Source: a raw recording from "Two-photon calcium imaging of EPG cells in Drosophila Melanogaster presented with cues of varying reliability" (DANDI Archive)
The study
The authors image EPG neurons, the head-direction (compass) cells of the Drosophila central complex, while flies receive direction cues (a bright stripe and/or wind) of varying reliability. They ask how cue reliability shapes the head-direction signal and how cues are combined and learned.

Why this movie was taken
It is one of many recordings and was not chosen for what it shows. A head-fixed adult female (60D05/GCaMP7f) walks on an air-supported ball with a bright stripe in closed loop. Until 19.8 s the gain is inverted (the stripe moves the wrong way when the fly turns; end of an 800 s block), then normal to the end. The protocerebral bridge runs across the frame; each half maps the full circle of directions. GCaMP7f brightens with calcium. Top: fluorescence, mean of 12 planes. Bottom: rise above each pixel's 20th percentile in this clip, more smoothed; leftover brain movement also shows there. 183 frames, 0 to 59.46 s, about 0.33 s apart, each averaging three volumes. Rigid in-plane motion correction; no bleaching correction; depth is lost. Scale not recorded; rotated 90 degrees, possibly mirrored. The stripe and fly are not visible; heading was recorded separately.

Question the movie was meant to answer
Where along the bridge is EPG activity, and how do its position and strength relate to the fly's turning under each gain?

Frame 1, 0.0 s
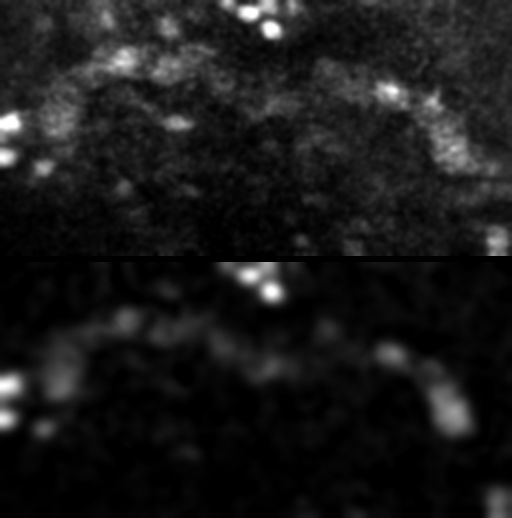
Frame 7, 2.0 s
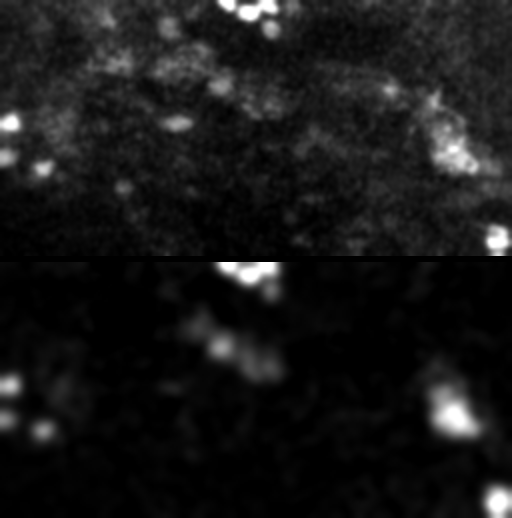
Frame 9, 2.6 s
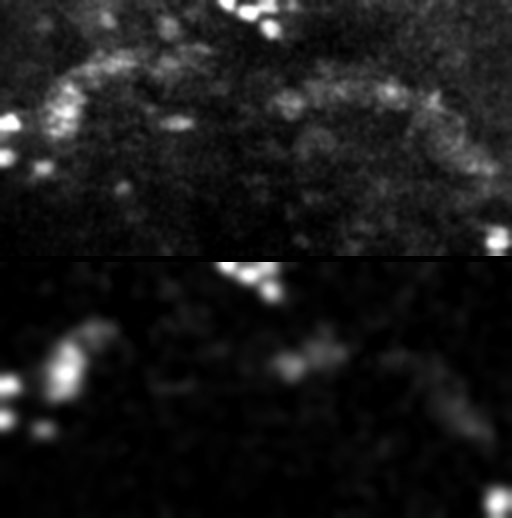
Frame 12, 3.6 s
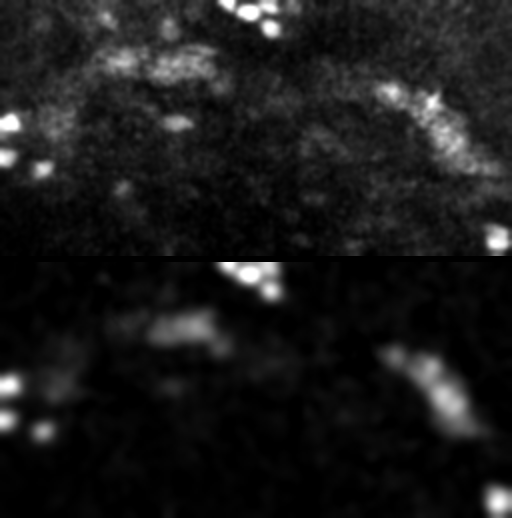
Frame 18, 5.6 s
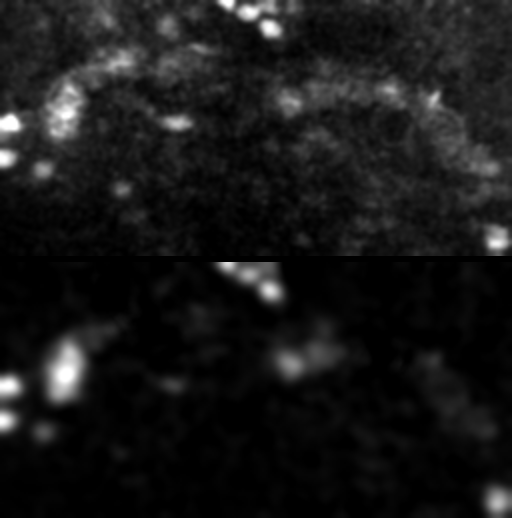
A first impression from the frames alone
The compass seems to stop following the inverted stripe and start following self-motion about 6 s before the gain is restored. Notes and recorded heading: in the large turns up to about 12 s, the bump moves with the sign expected if the inverted stripe leads. From about 13.5 s, still under inverted gain, it moves with the sign it keeps under normal gain. The bump-heading offset then barely changes across the 19.8 s switch. In the frames, the bump passes the switch with no jump. Inference: late in a long conflict block the network may down-weight an unreliable visual cue, so restoring the gain requires no realignment. The evidence is a few turns at 1.5 s heading samples, and large early steps near half a circle leave their sign open to aliasing.

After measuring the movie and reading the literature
Fly compass begins tracking turns before gain restored
In one fly, the compass signal followed the wrongly moving stripe during a few large turns and then, about six seconds before the stripe was put right, began to follow the fly's own turning; the source paper already describes this kind of relearning, and its cause could not be tested here.

The decisive test, bump against heading and stripe at full rate over the whole 800 s block, could not be run: the clip holds its last 19.8 s and gives heading every 1.5 s. Why the compass changed is therefore untested.

Compass neurons in the fly bridge carry a bump that turns against the fly's heading. With the stripe's gain inverted, stripe and self-motion call for opposite bump movements, so the sign shows which leads. In normal gain, strong reversals appear in 0 of 47 five-sample and 0 of 70 nine-sample windows with enough turning, though only 28 and 42 of these are clearly self-led.

In fly 25, under inverted gain, the bump first keeps a steadier offset to the stripe (0.86, against 0.36 for self-motion, 0-12 s). From 13.5 to 19.5 s it keeps one to self-motion (0.96 against 0.23), as in normal gain (0.95 against 0.19). Offsets are circular, so aliasing does not decide the sign. Bridge halves, panels and periods agree. Mismatched bump and heading gave this pair in 0 of 713 overlapping and 0 of 17 independent windows. A simulated self-led bump with the same averaging never looked stripe-led (0 of 3000). The observation holds, but on three early steps, all stripe-signed, and three late ones, of which two are self-signed. A self-led bump that jumps twice fits nearly as well (2.11 against 1.47).

The reversal repeats clearly in 1 of 5 other movies, where it comes about 24 s after inversion began; a second depends on window placement; one stays stripe-led, one is mixed, one hardly turned. Crossing the switch without a jump says little, since the stripe-led fly does so too. More telling, the self-motion offset before the switch lies within about 20 degrees of the later one, though chance gives that about one time in ten.

The source paper reports the phenomenon: in some flies the bump at some point begins tracking heading during inverted gain, shown per its caption in Fig. 6b and scored by a remapping index. It argues that learners invert the stripe's meaning and do not ignore it. This clip cannot separate these, so 'down-weighting' is unproven.

A behavioural rival remains. Fast swings end by about 15 s, and cell bodies then dim as the brain moves in depth. Across 11 inverted windows the index did not follow bump speed (p 0.54), but that is too few to exclude it.

I judge an instance of the paper's remapping most likely (about 60%). What is left as new is the timing and offset in one fly; rapid alternation is a guess.

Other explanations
(1) State-dependent control, about 20%. For: fast bump swings (17-51 deg per frame) end by about 15 s; somata dim from about 15 s as the brain moves in depth (236 to 144 and 242 to 111). Against: the sign changes slightly earlier; across 11 non-overlapping inverted windows in 5 flies the index does not follow bump speed (rho 0.21, p 0.54) or heading-step size (rho -0.46, p 0.15), though n is too small to exclude it.
(2) Self-led compass with offset jumps during poor early tracking, about 15%: two free jumps give 2.11 against 1.47; early coherence is lower (0.36-0.55 against 0.5-0.8).
(3) Chance from few turns, about 4%: 0 of 713 overlapping and 0 of 17 independent windows; 17 sets only a loose bound.
(4) Artefact of projection, averaging or excerpting, about 1% for the sign: halves and panels agree and 0 of 3000 averaged self-led simulations reach it. Depth projection and 0.33 s averaging blur fast turns but do not reverse sign. Excerpting can make one of many alternations look like a single event.

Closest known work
Nearest: PMC12321575 (opened): same experiment and phenomenon, bump going from unpredictable or cue-led to HD-tracking during inverted gain. Left as new: only the timing in this fly, seconds before the gain is restored, and the offset carried through the switch. PMC9729112 (opened by keyword): dopamine promotes plasticity of this network during orienting; no inverted gain in the passages returned. PMC5440168 (opened by keyword): bump tracking with closed-loop gain fixed at 1; no inversion. PMC9286743 (abstract only): ring-attractor model learns path integration from visual supervision. PMC3866453 (abstract only): rodent cue conflict modelled by plastic visual remapping. PMC8865642 (abstract only): human heading, combination versus competition of self-motion and landmarks.

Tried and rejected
Unwrapped bump traces: rejected for sign because frame steps can exceed 90 deg; circular offset used instead. Frames around the transition viewed: two bumps move together, no splice or repeat seen. Period error: no effect. Absence of a jump at 19.8 s as evidence of down-weighting: rejected, since stripe-led 15981909 shows none either. My first count of 2 of 5 replicates: cut to 1, because 15981918 depends on window placement. Speed as the cause: not supported, not excluded. Not possible: full 800 s block, full-rate heading, stripe record. Searches returned no other fly inverted-gain study.

